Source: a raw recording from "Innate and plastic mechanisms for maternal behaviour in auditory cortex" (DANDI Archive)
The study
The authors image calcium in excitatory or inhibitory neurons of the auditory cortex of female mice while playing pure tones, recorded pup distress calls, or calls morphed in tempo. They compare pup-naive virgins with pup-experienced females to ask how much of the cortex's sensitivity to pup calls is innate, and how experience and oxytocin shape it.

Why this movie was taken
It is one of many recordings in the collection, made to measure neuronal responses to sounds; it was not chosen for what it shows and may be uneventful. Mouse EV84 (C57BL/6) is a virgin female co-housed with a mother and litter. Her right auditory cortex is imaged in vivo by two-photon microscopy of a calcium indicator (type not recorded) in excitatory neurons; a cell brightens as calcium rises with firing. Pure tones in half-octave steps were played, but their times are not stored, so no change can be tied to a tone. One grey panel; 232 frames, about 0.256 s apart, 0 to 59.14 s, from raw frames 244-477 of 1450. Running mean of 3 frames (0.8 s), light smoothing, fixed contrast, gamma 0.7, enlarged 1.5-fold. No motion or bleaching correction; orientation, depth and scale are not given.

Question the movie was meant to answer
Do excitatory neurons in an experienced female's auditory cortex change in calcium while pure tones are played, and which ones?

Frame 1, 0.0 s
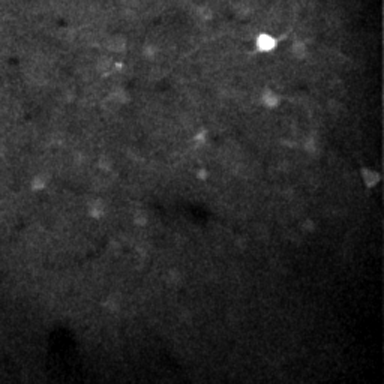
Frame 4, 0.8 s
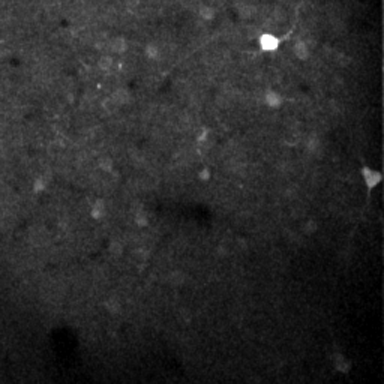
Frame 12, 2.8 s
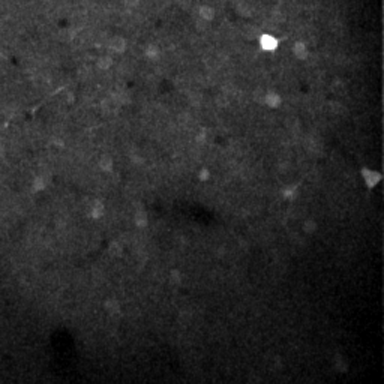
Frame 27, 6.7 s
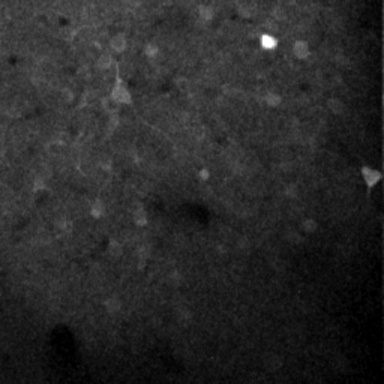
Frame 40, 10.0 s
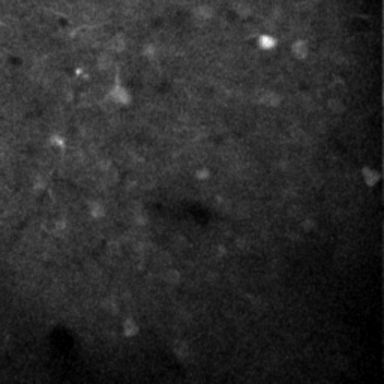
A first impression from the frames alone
A multi-element activity sequence may recur, with roughly the same order and a lag near 45 to 47 s. In the frames, the first second catches the brightest neuron saturated with its curved dendrite lit. The cell below it and the vessel-side cell are already fading, and the edge triangular and far-corner somata are rising. From 40 to 46 s the same five cells are recruited: brightest, cell below, vessel-side, then triangular and corner together. Two small structures may share the lag. A punctum among the upper-left somata is lit at 0.0-0.8 s and appears again at the same place at 45.6-46.3 s. The three-point neurite noted at 3.3 s returns at 49.4-50.7 s. The triangular neuron also fires at 7.2 and 15.6 s without the full group, so the group is not one obligate unit. Inference: a repeated sound sequence, a stereotyped population event or a repeated arousal/movement event could replay an ordered ensemble. The onset of the first occurrence was cut off, and other cells active in the first 10 s do not repeat at this lag.

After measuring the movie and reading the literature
Some sound-cortex cells light again 46 seconds later
In a mouse's auditory cortex a minority of the cells and fibres that light up early light up again about 46 seconds later, not as one repeated ordered sequence, and three other recordings made with tones show the same interval, so a repeating series of sounds is the likely but untested cause.

In this female's auditory cortex, 3 of 12 units that rise early in the clip rise again 177-183 frames (about 46 s) later, where shuffling whole co-active groups gives 0.5 (p 0.016); 9 of 12 do not. The test that would establish the cause, alignment to a tone log, cannot be run because none is stored.

Timed by waveform, the corner soma, triangular cell, a punctum, the vessel-side cell and the three-point neurite recur at 45.3, 45.6, 45.8, 46.1 and 46.6 s, the punctum and neurite at the same place. The triangular cell fits 14.6 s equally well. Other cells reuse other lags, such as 1.8 to 36.9 s.

The claim of one ordered sequence fails. The brightest neuron saturates both times, but its curved dendrite peaks while the vessel-side cell is already fading in the first episode, and before the cell below and the vessel-side cell in the second; its lag is 41.2 s. The cell below has no definite lag. Only a loose order, vessel-side cell and punctum before triangular and corner cells, is seen twice.

Within this movie several tests find nothing: coincidence of units and blobs, a 20-frame grid, and similarity at exactly 180 frames. The lag gains weight from the three other tone recordings, two from other mice. There 5 of 9, 2 of 10 and 7 of 22 early units recur, 14 of 41 in all against 2.1 expected (p 0.0003), and summed image similarity peaks at exactly 180 frames. Ensembles 180 frames apart match by eye in two, and those two show a 5.12 s onset grid. File lengths of 900 and 1440 frames are multiples of 180. Against this, one of the three is p 0.055 alone, two have competing lags of 134 and 201 frames, and the pup-call recording is contradictory: no unit recurs (0 of 11), yet its image similarity peaks at 180. The naive mouse had one early unit and tests nothing.

A cyclic sound schedule is the best explanation (about 80%). It is inferred. Partial recurrence fits known trial-to-trial variability (PMC12685297) and stimulus-specific assemblies (PMC9534770). Running averages blur onsets by under a second and cannot make a 46 s lag; the excerpt cuts off the first episode and allows a single repeat. The source Methods could not be opened.

Verdict: some elements recur, fixed order does not, and the likely cause is ordinary repetition of sounds.

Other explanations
1) Chance overlap of sparse, repeatedly active units in this movie (about 14%): supported by non-significant coincidence tests and reuse at other lags; against it, p 0.016 here and the pooled held-out result.
2) Internally generated ordered replay (about 3%): against it, the brightest neuron changes order and different mice share one lag.
3) Repeated arousal or movement (about 2%): no behaviour record; image-shift autocorrelation in this movie has no peak at the lag (0.10, within range of other lags). Startle locked to the sounds cannot be separated from hearing.
4) Motion, focus, display or processing (about 1%): the 3-frame mean blurs onsets by under 1 s and cannot create a 46 s lag; clipping hides the brightest cell's onset; the excerpt cuts off the first episode and allows one repeat only. No shifts above 1 px here. rec_15980502 does shift by several pixels: discarding its moved frames left no pairs; after registration 7 of 22 units recur and the cells are visible.

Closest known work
Nearest opened: PMC9534770 (passages). Two-photon imaging of mouse auditory cortex; sounds evoke stimulus-specific assemblies that are compared across repetitions and with ongoing events. Same: recurring ensembles. Differs: known sound times, 12 trials per sound, 30 Hz. Left as new here: only that a likely stimulus period can be read from these unlabelled recordings, a fact about the dataset rather than biology.
PMC12685297 (passages): repeated tones recruit differing subsets of co-tuned cells; would explain partial recurrence. Differs: known tones, holographic stimulation.
PMC8387235 (passages): related study; tones at 0.5-1 Hz to locate auditory cortex, not this schedule.
PMC13321355 (passages): cites Schiavo et al. 2020; no stimulus timing seen.
PMC4697675 (search abstract only): local populations fall into few response states.

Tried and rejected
Coarse population-vector similarity: many lags, dominated by single repeated units. Strict unit and blob coincidence: not significant here; a check misses rises cut off by the clip start. Event-grid search in this movie: none. Motion censoring of rec_15980502 removed all pairs; replaced by registration. Per-unit circular shifts treat co-active units as independent and are optimistic; replaced by group shifts in a check. The 45-47 s lag came from this movie; 180 was refined after lags near 46 s were seen in several movies and from file lengths, so the held-out test is not fully blind. Units, though at least 24 px apart, may still include parts of one cell.

